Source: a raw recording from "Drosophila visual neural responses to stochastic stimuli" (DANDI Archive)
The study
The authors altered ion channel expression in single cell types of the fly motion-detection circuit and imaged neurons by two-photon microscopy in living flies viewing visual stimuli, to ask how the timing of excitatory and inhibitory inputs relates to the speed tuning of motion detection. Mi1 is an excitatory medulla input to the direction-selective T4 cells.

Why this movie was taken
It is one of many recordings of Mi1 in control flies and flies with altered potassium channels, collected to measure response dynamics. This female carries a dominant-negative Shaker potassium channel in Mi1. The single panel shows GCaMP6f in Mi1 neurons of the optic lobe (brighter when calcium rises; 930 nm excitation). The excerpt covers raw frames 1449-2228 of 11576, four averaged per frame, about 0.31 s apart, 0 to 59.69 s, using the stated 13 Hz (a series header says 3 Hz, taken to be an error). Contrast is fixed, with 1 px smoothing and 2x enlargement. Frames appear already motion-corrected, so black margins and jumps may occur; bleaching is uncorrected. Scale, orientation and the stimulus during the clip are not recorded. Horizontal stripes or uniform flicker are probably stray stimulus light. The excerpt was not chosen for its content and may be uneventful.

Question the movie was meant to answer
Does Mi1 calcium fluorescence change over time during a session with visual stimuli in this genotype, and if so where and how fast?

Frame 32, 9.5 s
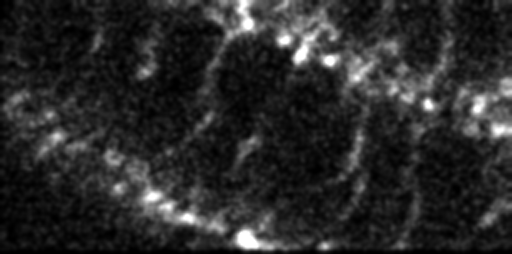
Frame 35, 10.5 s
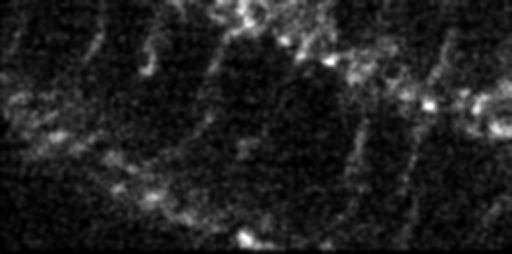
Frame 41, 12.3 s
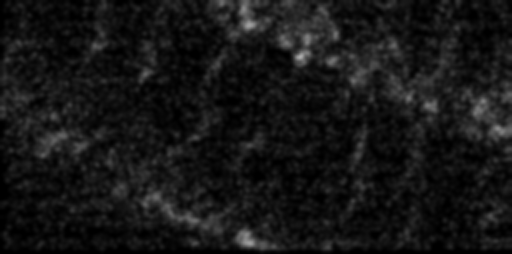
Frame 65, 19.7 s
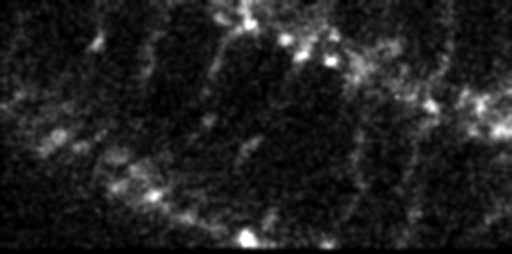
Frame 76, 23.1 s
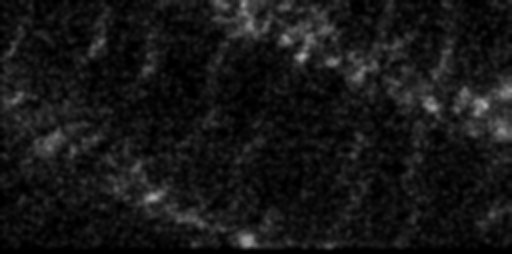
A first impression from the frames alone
A short dip about 1 s before the main rise recurs at the same phase in nearly every 10 s cycle. The notes record lows or dips at 8.6, 18.8 (just before the lasting rise), 28.6, 38.8-39.1, 48.6 and 58.8-59.1 s, each followed within about 1 s by the strong shared rise. The 39.1 to 39.4 s pair and the 48.0 s versus 48.6 s course show it best. The notes treated several of these dips one by one and blamed small brain movements, but unrelated movements should not fall at phase 8.6-9.1 s six times. Inference: the stimulus is probably a repeated sequence with a dark or low-drive moment just before a strong bright moment, so part of the sub-second structure would be a reproducible Mi1 response. A stimulus-locked movement would give the same timing. The dip varies in depth and the 18.8 s one is only the end of a longer low.

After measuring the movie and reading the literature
Dips before the rise often follow dark flickers
In one fly, five of six brief dimmings of visual neurons just before a large brightening came a third of a second after stray screen light fell, as expected of cells that follow light; why they share the same timing in the cycle is not settled.

What could not be tested comes first: there is no stimulus record, red marker or unaveraged trace, so cause is inferred from stray screen light in dark pixels, and axial movement is not excluded.

Mi1 is an ON neuron, expected to dim in darkness. The reader saw a dip about 1 s before each large rise and proposed a repeated stimulus with a dark moment. A local minimum is there in 6 of 6 cycles and a measurable drop in 5 of 6. In-plane movement at those frames is ordinary. Whether the phase is special is borderline: P = 0.010 or 0.001 in a window chosen after looking, 0.06 when that choice is allowed for, and 39 comparable minima occur in the minute.

Stray light is about twice as variable in one half of each 10 s cycle, here and in 4 of 4 usable other movies. I infer flicker alternating with a steady or low-contrast period. In flicker, calcium follows stray light by one frame, 0.31 s, and prediction from stray light works in 6 of 6 left-out cycles here (pooled r = 0.62). Pooled r in the others is 0.43, 0.13, 0.45 and 0.51, so one is weak. Stray light was low before 5 of 6 dips, against 7 of 23 other minima. The dips are therefore probably light-driven. The exceptions matter: the dip at 8.6 s is not predicted, most are deeper than predicted, and 16 of 23 other minima lack a dark moment.

The shared timing is unresolved. A sequence repeating every 10 s fails (r = -0.02 over 15 pairs). Cycles two apart do resemble each other in this movie (calcium rank 1 of 49 lags, 4 pairs; stray rank 4, 6 pairs), but calcium in the other four does not, so a 20 s repeat is possible, not shown. Across the other four, 17 of 22 cycles dip at flicker end on raw traces but only 11 of 22 once slow trends are removed. Chance plus a fixed flicker end is about as likely as not.

The rise near flicker end occurs in 5 of 5 scored cycles of this fly; the other ShDN fly falls in 6 of 6, so it is not credited to the genotype.

Processing could contribute. Four-frame averaging blurs the dip and limits lag to 0.31 s; six cycles is few, from an excerpt of 780 of 11576 raw frames; fixed contrast clips 3% of dark-pixel values to zero. None creates a one-frame lag.

The nearest paper opened, PMC13211874, already shows Mi1 calcium following light. The source paper was closed. Aligning the whole recording to its stimulus would settle the timing.

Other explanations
1. Repeated sequence or programmed dark moment before flicker ends (the reader's inference), about 0.4. For: 5 of 6 dips follow low stray light; stray dips are deeper than random in the last 0.5 s in the main movie (P = 0.02 raw, 0.04 high-passed); cycles two apart correlate (stray 0.23, rank 4 of 49 lags, 6 pairs; calcium 0.38, rank 1 of 49, 4 pairs; still 0.21 and 0.34 without the last second), which suits a 20 s repeat. Against: a 10 s repeat fails (stray r = -0.02 over 15 pairs, -0.01 in the last 1.25 s; odd pairs -0.18); in the four other movies two-cycle calcium ranks only 14, 19, 25 and 21 of 49, and stray ranks 13, 31, 8 and 2. The flicker end was fitted to the same stray light, which can favour excursions near it.
2. Movement, about 0.05. In-plane residuals ordinary; axial movement untested.
3. Stray light adding directly to arbour brightness, under 0.05. Dark pixels average about 9 display units, arbours change by tens; lag is one frame (r 0.15 at zero, 0.62 at one).
4. Intrinsic oscillation of mutant Mi1, about 0.05: light predicts all 6 cycles here, but 16 of 23 other minima are unexplained.

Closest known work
PMC13211874 (opened, passages) is nearest: GCaMP6f two-photon imaging of Mi1 with full-field flashes and ternary white noise. Light onset gives a transient then a plateau, light offset a return to baseline; the receptive field has a fast ON and slow OFF subfield. Same: cell, indicator, calcium following luminance. Different: no flicker/steady alternation, no ShDN. What remains new: only the unexplained shared phase and this fly's rise at flicker end.
PMC6079023 (opened, passages): Mi1 depolarises with light increases and hyperpolarises with decreases; calcium falls on inhibition. Same sign; different indicator and optogenetic drive.
PMC11450186 (opened, passages): luminance gain control; cites Matulis et al. on contrast adaptation. No Mi1 dip in the passages returned.
PMC7003801 (Matulis et al.; not in the open collection): unverified lead on contrast switching.
PMC6884396 (opened, passages): nothing relevant.

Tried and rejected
Scale-plus-offset frame fit: offset contaminated by arbour brightness; replaced by dark pixels with arbour crosstalk regressed out. First flicker-window fit chose the quiet half in three movies; redone. My first conclusion, that the shared phase is mostly chance, was weakened by the fixed-window test. The earlier held-out test (r = 0.62, 18 frames) left out frames neighbouring its training frames; the leave-one-cycle-out test replaces it, though the high-pass still uses neighbouring frames. Average calcium one frame after dark events: -0.159 main (SE 0.032), -0.079 sloRNAi (0.037), -0.021 control (0.020), -0.008 ShDN 3020 (0.007), +0.015 slo (0.041): clear only in the main movie. Calcium similarity in the last 1.25 s (r = 0.63) includes the start of the rise. Stray light of the two clips with the same raw range matches only at r = 0.26.

